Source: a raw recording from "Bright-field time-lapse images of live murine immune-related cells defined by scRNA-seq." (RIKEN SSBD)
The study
The depositors filmed single live mouse cells in bright field, then isolated each with an automated cell picker and profiled it by single-cell RNA sequencing, which gave its type. One set covers three cell lines (T cell, leukemia, hematopoietic progenitor); the other covers primary blood CD4+ T, CD8+ T and B cells.

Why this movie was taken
It is one of many recordings in a collection pairing live-cell images with sequencing-defined types, and was not chosen for any event. The central cell was assigned to the leukemia line; the lines were imaged as a mixture (inferred from the file name). Greyscale transmitted light, one focal plane, 20x objective; brightness is optical contrast and depends on focus, with no reporter. 30 frames, 1 min apart, 0 to 29 min. The field is a 32 x 32 µm crop, enlarged 4x from 100 x 100 pixels (0.08 µm per pixel as shown), with fixed contrast. The crop appears re-centred on the cell in each frame (inferred), so travel cannot be read, and debris or neighbours may shift with it. Any other cell is of unknown type. No treatment or control is recorded; medium, temperature and substrate are unknown.

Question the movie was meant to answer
No specific question is recorded; what do the cell's outline, surface and internal texture look like over 29 min, and do they change?

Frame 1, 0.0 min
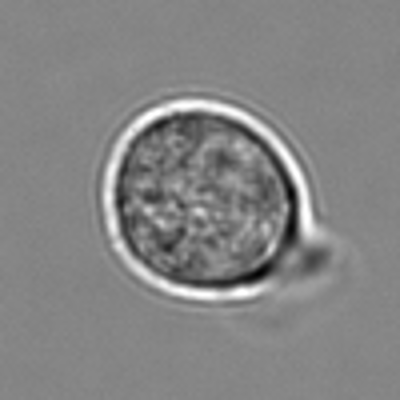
A single mouse leukaemia cell is being filmed, one of a suspension-type blood lineage, typed afterwards from its own transcriptome. Cells like this are normally kept round by a contractile actin-myosin cortex under the membrane, which resists the pressure of the cytoplasm. Where the cortex weakens or detaches, the membrane can bulge as a bleb; where actin polymerises or contraction is polarised, the cell can form a ruffle or a tail-like uropod. With no reporter or treatment, the recording simply asks how stable outline, surface and interior are over half an hour.

At the start the cell looks intact and under tension: its body is nearly round, about 14 µm across, with a smooth, sharply refracting edge around most of its circumference. The interior is finely granular, consistent with organelles and vesicles packed around a large nucleus, but I cannot draw a nuclear boundary with confidence. Symmetry is broken on one side, where the edge draws out slightly and the bright rim gives way to a faint, thin projection a few micrometres long with a denser spot. This is probably a protrusion lying partly out of focus, such as a thin veil, bleb or uropod; attached debris remains possible. Whether it changes shape along with the cell edge should help separate these.

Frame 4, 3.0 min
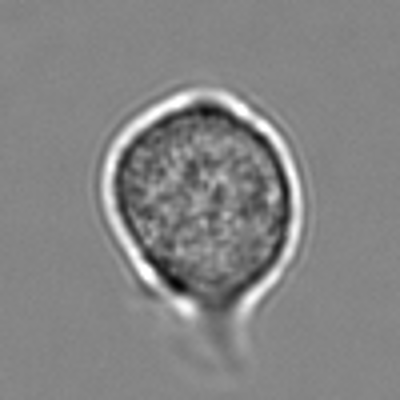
The cell is actively remodelling one pole while most of its surface stays smooth, so the projection is a living protrusion and attached debris now looks unlikely. By 1 min this pole had broadened into a ragged edge with several small projections and a finger about 3 µm long. By 2 min it was a single compact lobe, and now the body tapers through a neck into a faint tail about 5 µm long, partly out of focus.

Turnover within a minute fits actin-driven ruffling, with cortical contraction probably gathering the membrane into a uropod-like tail. Blebbing could contribute, but the ragged edge and tapered neck fit it less well than a round bulge would. The tail points in a different direction from the first projection; the cell may have rotated, or activity may have shifted along the cortex. The opposite pole has also become bluntly angular, so cortical tension is probably no longer uniform. Whether the tail trails a migrating cell cannot be told in this re-centred view.

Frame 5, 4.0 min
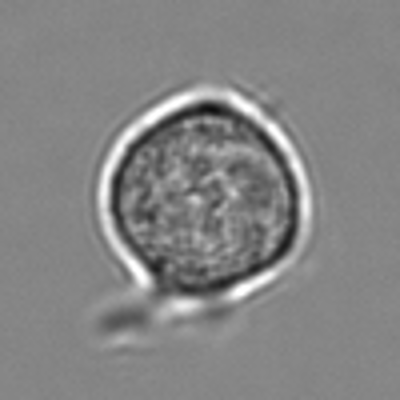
The cell has taken back the tapered neck and is rebuilding its protrusion a few micrometres further along the same side, so the active patch of cortex is moving within a minute. Where the neck opened at 3 min, the body now ends in a rounded, nearly continuous edge, as expected if the cortex contracted and pulled that cytoplasm back in. The remaining gap in the edge lies to one side and leads to a blurred lobe about 4 µm long, swept sideways beneath the body. Faint material still fringes the old site, so the tail may have swung over rather than been fully replaced.

The blunt opposite pole has kept its direction, which argues against simple in-plane rotation of the cell over this interval and favours shifting actin and contraction. Individual granules cannot be matched between the frames; organelle movement, tumbling or a small focus change could each explain that.

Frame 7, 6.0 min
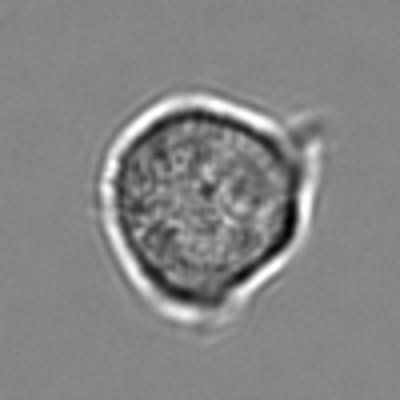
The cell has withdrawn the swept lobe and put out a new protrusion on a different flank, so remodelling is not tied to one fixed pole. By 5 min the lobe was gone, leaving a knob about 1-2 µm long and a more angular body; a faint spot also appeared outside one lateral corner. By 6 min a flap about 3-4 µm long stands off that flank, nearer the blunt pole, with a flattened, slightly indented edge beside it. A thin fringe remains near the old site.

Actin is probably building a ruffle or membrane fold here while the neighbouring cortex contracts. Having two sites at once argues against simple in-plane rotation, though tumbling could bring an existing fold into focus. The earlier uropod-like reading now looks weaker, since a uropod normally stays at a stable rear. The body keeps roughly its size and remains granular, with no visible sign of swelling or collapse.

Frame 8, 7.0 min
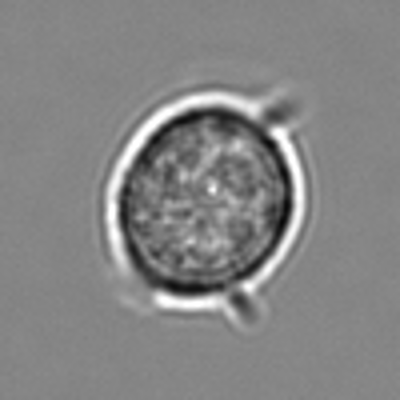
The cell has smoothed its outline while keeping at least two small protrusions, so cortical tension is probably becoming more even across the body as membrane activity stays confined to narrow patches. The indented flank and angular corners of 6 min have smoothed into a slightly oval outline, about 14 by 15.5 µm inside the bright rim. The flank flap has narrowed to a blurred stub about 3 µm long, and the fringe at the old site is now a distinct knob of similar length. A third, fainter fringe interrupts the edge near that knob.

The stub and the knob have both shifted the same way around the edge, by roughly 10-15°. The coarse interior pattern also matches best after a turn of about 12° in that direction, so a small turn of the whole cell now fits this step, with local actin remodelling reshaping the projections. The match is modest and single granules cannot be followed, so coordinated cortical flow remains an alternative, and the coarser texture may reflect tilt or focus. Persistence of two sites further weakens the single-uropod reading.

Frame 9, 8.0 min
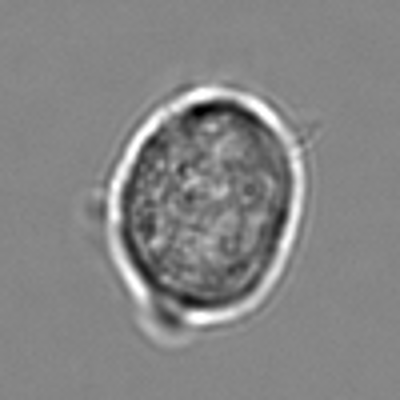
The cell has changed from slightly to clearly oval while redistributing its edge activity, so the more even cortical tension suggested at 7 min was brief. It is now about 17 by 13.5 µm inside the bright rim. Its projected area is roughly 9% larger than a minute ago but close to its size at 4-6 min, which fits reshaping or a tilt of a non-spherical cell better than lasting swelling. Uneven actomyosin contraction could squeeze the flanks.

The knob's former site has closed into a continuous edge, and a broad, rounded lobe about 3 µm across now stands near the earlier faint fringe. Its smooth outline fits a bleb or blunt actin-supported fold. The flank stub has dwindled to a thin whisker about 2 µm long, perhaps a retraction fibre or filopodium, and a faint new spot lies off the opposite flank.

If these are the same three projections, they moved the same way by very unequal angles, so rigid in-plane rotation is insufficient; regrowth is equally plausible. Small ring-like features now appear inside, but organelle movement cannot be separated from tilt or focus.

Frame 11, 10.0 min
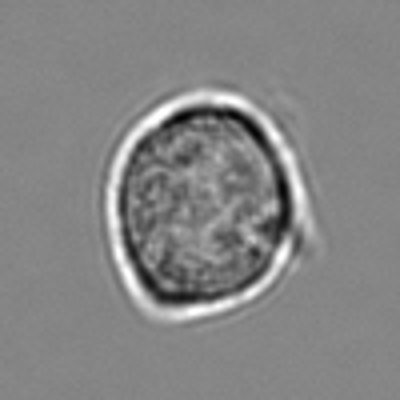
The cell has absorbed its broad lobe and moved membrane activity to another flank, roughly a quarter-turn away, with no sign of settling on one pole. By 9 min the lobe was gone apart from faint material outside a resealed edge. Withdrawal within a minute fits actomyosin pulling back a bleb or blunt fold, since blebs in other cells retract on about this timescale. Also at 9 min, the new flank's edge thinned and bulged slightly. By 10 min it bore a thin, tapering flap standing about 1-2 µm off the body.

Actin is probably raising a ruffle here, and the contrasting streaks just inside its base could be a membrane fold or organelles moved by cortical contraction. A bleb fits this flat, pointed shape less well. The former lobe site is now a blunt corner, suggesting renewed local tension there, though tilt could also expose it. Its similar position argues against whole-cell rotation carrying the lobe to the new site. Body size is little changed, so I see no swelling or collapse.

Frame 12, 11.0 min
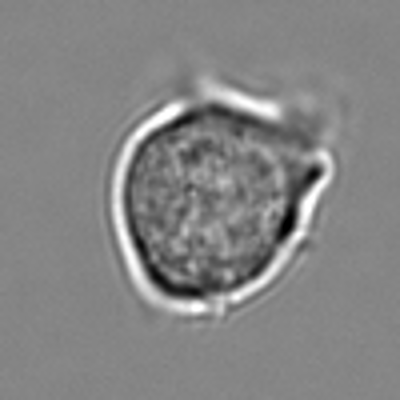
The cell has made its broadest protrusion so far, reopening a stretch of cortex centred about 50° around the edge from the 10 min flap, which has shrunk to a spur under 1 µm. The new protrusion has a base roughly 5 µm wide. One side rises into a sharply refracting finger about 3-4 µm long, while the rest blurs into a faint lobe reaching about 5 µm off the body, probably above or below focus.

A curved line now separates the granular interior from smoother cytoplasm at the base. Organelles may be excluded there by an actin meshwork, since pseudopods of neutrophil-like cells are filled with dense actin (PMC5614560), or fresh bleb fluid may not yet have carried them in; the line could also be part of the nuclear edge. The straightened shoulder and pointed finger favour actin-driven spreading over a single round bleb. The streaks behind the old flap are gone, fitting a transient fold or tilt. Two small edge breaks elsewhere suggest minor activity persists outside the main site.

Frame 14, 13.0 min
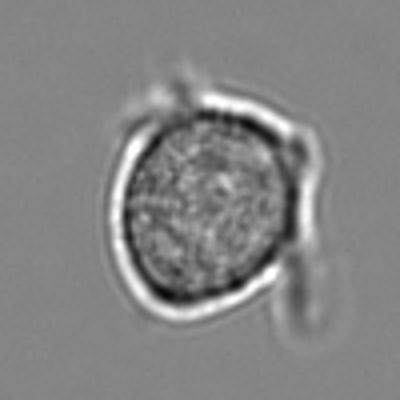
The cell has taken back most of its broad protrusion and extended a longer, narrower one about 60° around the edge. By 12 min the broad site had resealed into a shoulder still holding smooth cytoplasm; by 13 min only a bump about 1-2 µm high remains, and granules again lie close to the membrane. Because the smooth zone shrank with the protrusion, local organelle exclusion is favoured, though the nuclear edge is not ruled out.

The new lobe lies near the 10 min flap's spur, so this cortex may have been reused. It grew from a faint fringe at 12 min to about 6-7 µm long with a blunt tip. Actin-driven extension or a pressure-driven pseudopod both fit, but it is blurred and could have swung into view.

One small edge break also became a rounded lobe about 5 µm wide at 12 min, then frayed, perhaps a bleb being retracted. From 12 to 13 min the active sites hold nearly the same places around the edge and the interior pattern shows almost no turn. In-plane rotation therefore explains little here, and the changes are mostly local growth and retraction, or tilt.

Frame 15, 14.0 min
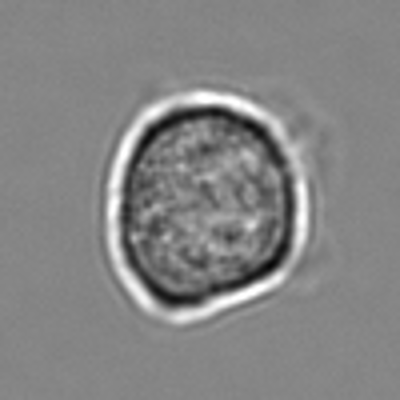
The cell has cleared nearly all its in-focus protrusions within a minute and re-formed an almost unbroken edge, a quiet outline comparable with its state at 9-10 min. The 6-7 µm lobe is gone, leaving a blunt corner and a faint trace outside it, and the frayed lobe site has resealed almost cleanly. A rise in actomyosin contraction across the cortex, with loss of actin support in the protrusions, could withdraw them together. The lobe was already blurred, however, and the interior pattern no longer matches the previous minute, so tilt or a focus change may also have removed some of them from view.

The low bump has been replaced by a faint, wide veil reaching about 3 µm off the body, beside a small weak spot in the edge, so membrane activity probably continues there above or below focus. Tension is still uneven: one end keeps the blunt corner present since 10 min, with a flattened flank. The body is about 14 by 16 µm, marginally longer than before, which could reflect returned cytoplasm, reshaping or tilt.

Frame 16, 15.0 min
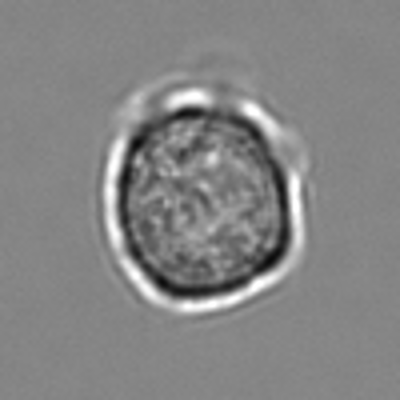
The cell has ended its quiet spell within a minute and reopened its surface, mostly where it had protruded at 11-13 min, so the withdrawal at 14 min was a pause and some cortex is being reused. Over the end that frayed at 13 min, a smooth, thin arch about 4-5 µm wide now stands 1-2 µm off the body. Beside it, a gap in the bright edge leads to a faint lobe reaching about 4 µm out, probably out of focus. On the flank that carried the broad protrusion of 11 min, a low rounded bulge occupies the weak spot under the 14 min veil, supporting continued activity there.

The granules stay behind a largely continuous body edge beneath the arch. This fits a membrane bleb lifted off its cortex, or a thin actin-supported veil; its smooth curve makes blebbing more plausible here than for the earlier pointed flaps. The former blunt corner and its flattened flank have become rounder, so contraction there may have eased, although tilt could contribute. The body is marginally shorter, with no sign of swelling or collapse.

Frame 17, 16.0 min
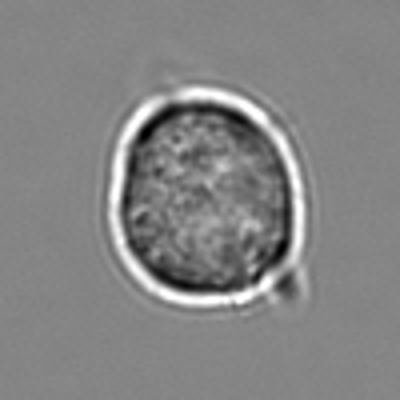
The cell has closed the active end seen at 15 min and switched its membrane activity to nearly the opposite side. The arch and flank bulge are both gone within a minute, leaving a nearly unbroken edge and only a faint trace outside the former arch. Such rapid resealing fits actomyosin rebuilding under blebs and pulling them back, though a collapsing thin veil would look similar.

At the corner that was still smooth a minute ago, a wedge-shaped flap now stands about 3 µm off the body, close to where the long lobe stood at 13 min, so this may again be reused cortex. The cortex under it is slightly indented, and contrasting streaks lie just inside, much as at the 10 min flap. Actin is probably lifting a ruffle while local contraction draws in the cortex, folding membrane or shifting organelles; a round bleb fits less well. Two bright spots near the cell centre stay close together in roughly the same place, which tentatively argues against a large tumble carrying an existing protrusion here. The body is about 14 by 16 µm, without visible swelling.

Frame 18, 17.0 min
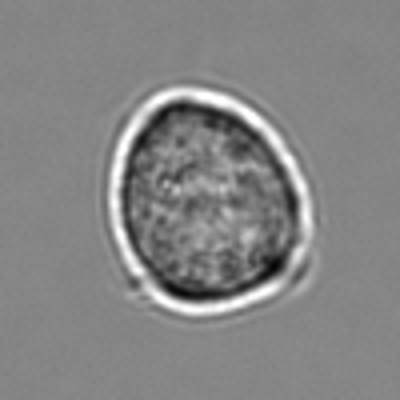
The cell is flattening its corner flap back against the body, and the cortex beneath has recovered from being drawn in. The 3 µm wedge is now a thin crescent about 4 µm wide and 1 µm high, the indentation has filled out and the streaks inside its base have gone. Loss of actin support in the ruffle, with local contraction easing, would explain both changes. The crescent resembles the 15 min arch, so a bleb or a collapsing veil is also possible.

About a quarter-turn away, a small spur 1-2 µm long has appeared on a previously smooth flank, probably a new ruffle or filopodium.

The body has become egg-shaped, narrowing toward the former arch end, which is now fully sealed, with one flank flattened. Stronger cortical contraction at that end could push cytoplasm toward the broad end, though tilt could look similar. Most granules cannot be matched, so the 16 min argument against a tumble remains weak.

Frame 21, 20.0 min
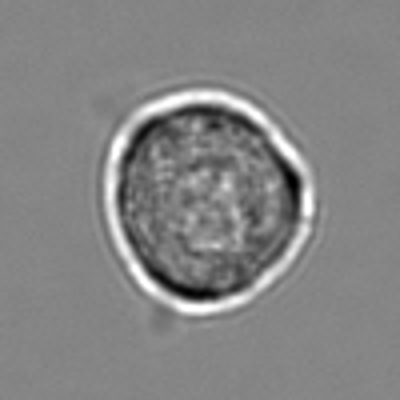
The cell has gone through another burst of protrusion and withdrawal, ending nearly round again. By 18 min the flank spur was gone and the crescent had shrunk to a faint fringe, while the body turned angular, probably from uneven cortical contraction. At 19 min it bore a thin, tapering spike about 4 µm long, roughly 30° around the edge from that fringe. Across the cell the edge was notched, with a faint lobe outside.

By 20 min the spike is gone and the notch has resealed. A filopodium-like actin bundle or a ruffle seen edge-on fits the spike better than a bleb; contraction probably withdrew it. The interior pattern matches well from 18 to 19 min but not from 19 to 20 min, so the spike may instead have swung out of focus as the cell tilted. A blunt corner near its former base, beside a slightly indented flank, suggests persistent local tension. Two faint spots outside other parts of the edge may be out-of-focus protrusions, one of them close to the former notch.

A patchy, ring-like texture now lies near the centre, perhaps nuclear structure or clustered organelles, but tilt or focus could reveal it. The body, about 15 µm across, shows no visible swelling.

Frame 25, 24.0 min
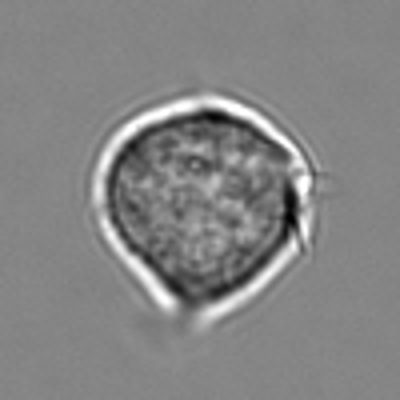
The cell has used one patch of cortex at least twice, folding out membrane at the blunt corner left at 20 min, withdrawing it and folding it out again. By 21 min that corner had drawn into a ridged, pointed flap about 2-3 µm long, with contrasting streaks along its base. By 22 min the flap was gone, with bright streaks just inside; the edge was sealed but angular at 23 min, and at 24 min a streaked flap with fine whiskers stands there again. Actin ruffles repeatedly raised and pulled back by contraction fit this better than round blebs. In neutrophil-like cells, sheet-like pseudopods last about 60 s and mostly collapse into filopodium-like strands (PMC5614560), so the whiskers could be such remnants.

On another flank, where the edge was notched at 19 min, a small break with a faint spot outside opened at 22 min and closed again. About a quarter-turn from the flap, a corner sharpened through 22-23 min, then opened at 24 min into a faint lobe about 3 µm long, probably out of focus. Local tension may have preceded a membrane or cortex opening there. The 20 min central ring has not persisted, so it is weak evidence for nuclear structure. The body remains about 15 µm across.

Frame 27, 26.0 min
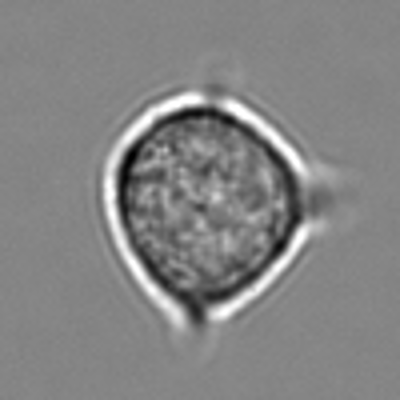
The cell is keeping several protrusion sites active in nearly the same places for minutes. At the twice-used corner, the streaked flap of 24 min flattened by 25 min into a smooth, thin cap over a dark fold. By 26 min it had reopened into a blurred lobe about 4-5 µm wide and long. A continuous inner edge still holds the granules back beneath it, so this could be a bleb off the cortex or an actin veil extending out of focus.

A quarter-turn away, the opening seen at 24 min has persisted and narrowed to a dark neck leading to a faint lobe about 4 µm long, probably squeezed by local contraction. On the opposite side from that neck, a smaller break has opened with a faint lobe outside it, present since 25 min. At 25 min a fourth patch, on the flank that opened briefly at 22 min, also lifted a faint fringe; it is smooth again at 26 min.

The three main sites shift little, and the interior pattern turns by no more than about 10°, which argues against a large in-plane rotation over this interval. Long-lived local weak spots or repeated actin assembly may explain their persistence. The body is about 14-16 µm across, without visible swelling.

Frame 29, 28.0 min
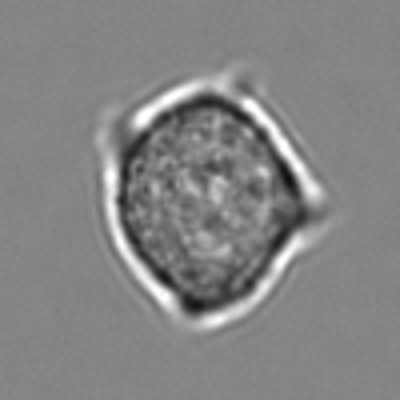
The cell is reopening a flank used briefly before while keeping two older sites, so its activity returns to a small set of places rather than only to new ones. On a flank that was smooth at 26 min but fringed at 22 and 25 min, about 140-150° around from the twice-used corner, the edge opened by 27 min into a faint lobe. It still stands about 2-3 µm out, partly out of focus, and fits a bleb or veil.

At the twice-used corner, the blurred lobe gave way at 27 min to a whiskered flap on one side, a fringe on the other and a sealed edge between. Now a sharp wedge stands there beside an indented flank, with smoother cytoplasm at its base. Actin-driven folding and local contraction fit this rebuilding better than one persistent bleb. The site a quarter-turn away has lost its lobe and resealed into a blunt corner, while the small break has become a flap about 2 µm long.

The body has lengthened to about 17 by 14 µm, probably through uneven contraction or tilt. The twice-used corner and the small break have shifted the same way by about 5-10°, while the resealed corner has not; a slight turn combined with local reshaping would fit.

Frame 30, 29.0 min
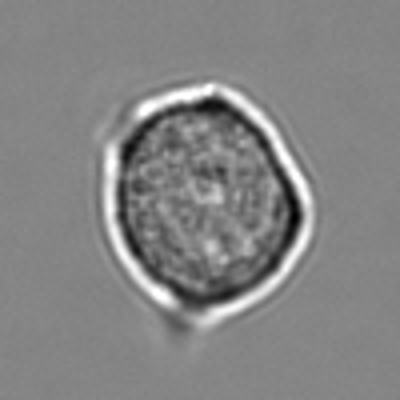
The cell has pulled in two of its protrusions within a minute while reopening an older site, so it ends the recording still remodelling. At the twice-used corner, the wedge is gone, a continuous rounded edge has replaced it, and the smooth cytoplasm at its base has largely disappeared, much as at 13 min. Contraction has probably withdrawn an actin-supported fold. The small flap has also resealed into a blunt corner.

A quarter-turn from the twice-used corner, the site resealed at 28 min has opened again into a faint lobe about 3 µm long, which favours a lasting weak spot or actin assembly site. The flank opened at 27 min still gapes, but its lobe is fainter.

A dark-and-bright pair near the cell centre keeps roughly its place, and the wider interior pattern also matches, arguing against a large tumble. The body has shortened slightly, to about 17 by 14 µm. Over 29 min, the cell repeatedly changed its edge without collapse or abrupt swelling; its projected area ends about 8% above the average of the first ten minutes, a small drift that focus or flattening could produce. No single pole held a lasting protrusion, yet the flank roughly opposite the twice-used corner stayed almost quiet throughout, a weak bias in where the surface moves. What drives this remains untested.

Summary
A living leukaemia cell kept a compact, granular body while its surface repeatedly protruded and withdrew. In blood cells generally, a contractile actin-myosin cortex resists internal pressure; actin assembly can raise ruffles, and weakened cortex can bleb. That balance probably operated here, but no molecule was labelled. The minute-scale turnover fits both: blebs retract over 1-2 min (PMC4632591), and sheet-like pseudopods of neutrophil-like cells last about 60 s (PMC5614560).

One pole formed a faint tail by 3 min, which was withdrawn at 4 min. Activity then moved among flanks, with two or more protrusions on a smooth, slightly oval body at 7 min, a broad protrusion at 11 min and a 6-7 µm lobe at 13 min. Most in-focus protrusions cleared at 14 min, but at 15-16 min the cell reopened close to sites used at 11-13 min. After the edge resealed again at 20 min, one corner folded and withdrew repeatedly (21-29 min), and several other sites persisted or reopened. The body alternated between smooth, oval and angular without collapse or abrupt swelling, so local remodelling coexisted with overall integrity. No stable front or rear emerged, although one flank stayed almost quiet. Two of three other leukaemia-line cells examined from the collection were elongated for much of their recordings, with a tail-like extension, so this compact form does not represent the whole line.

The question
The movie answers this partly: clearly for outline and surface, weakly for interior. The outline changes from smooth and nearly round (0, 20 min) to clearly oval (8, 12 min) or angular (5, 23 min), with body dimensions of about 13-17 µm. Projected area drifts up by about 8%, as small drifts do in other movies of the set, so focus may contribute. The surface is mostly smooth but interrupted by short-lived flaps, lobes and whiskers, often changing within a minute; the same sites are often reused (10-16 and 21-29 min). The interior stays granular throughout. Its coarse pattern matches between most neighbouring minutes with turns of about 20° or less, but the match is lost at a few steps (notably 13-14, 19-20 and 22-23 min), where tilt, focus change and organelle movement cannot be separated. No nuclear boundary is secure. One focal plane leaves protrusions above or below unresolved, and one cell cannot define its type.

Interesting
1. Protrusions seem to return to a limited set of sites, at 10-16 min as well as after 21 min, while about 70° of the edge stays almost quiet. This could mean lasting actin assembly sites, weak cortex or a weak polarity. Confidence is low to moderate: this is one cell, and its orientation is not secure across the unmatched steps. Longer volumetric imaging with F-actin and myosin reporters and fixed surface landmarks would test it.

2. Smooth cytoplasm appears beneath some protrusions (clearest at 11-12 min, smaller at 28 min) and shrinks as they withdraw (13, 29 min), whereas the flaps at 10, 16 and 21 min have streaked bases. An actin meshwork may exclude organelles, or bleb fluid may enter first, and the two base types may reflect different protrusions. Confidence is low to moderate for the pattern, low for its cause. Imaging F-actin, membrane, organelles and nucleus together would distinguish these, including nuclear edge.

3. Separate protrusions cleared almost together at 14 min, then reappeared within a minute. This might reflect a brief cell-wide contraction pulse. Confidence is low because the interior pattern also changed at that step, so tilt or focus may account for it, and the outline was as quiet at 9-10 min. Faster 3D imaging with myosin and RhoA activity reporters, plus ROCK inhibition, would test this.

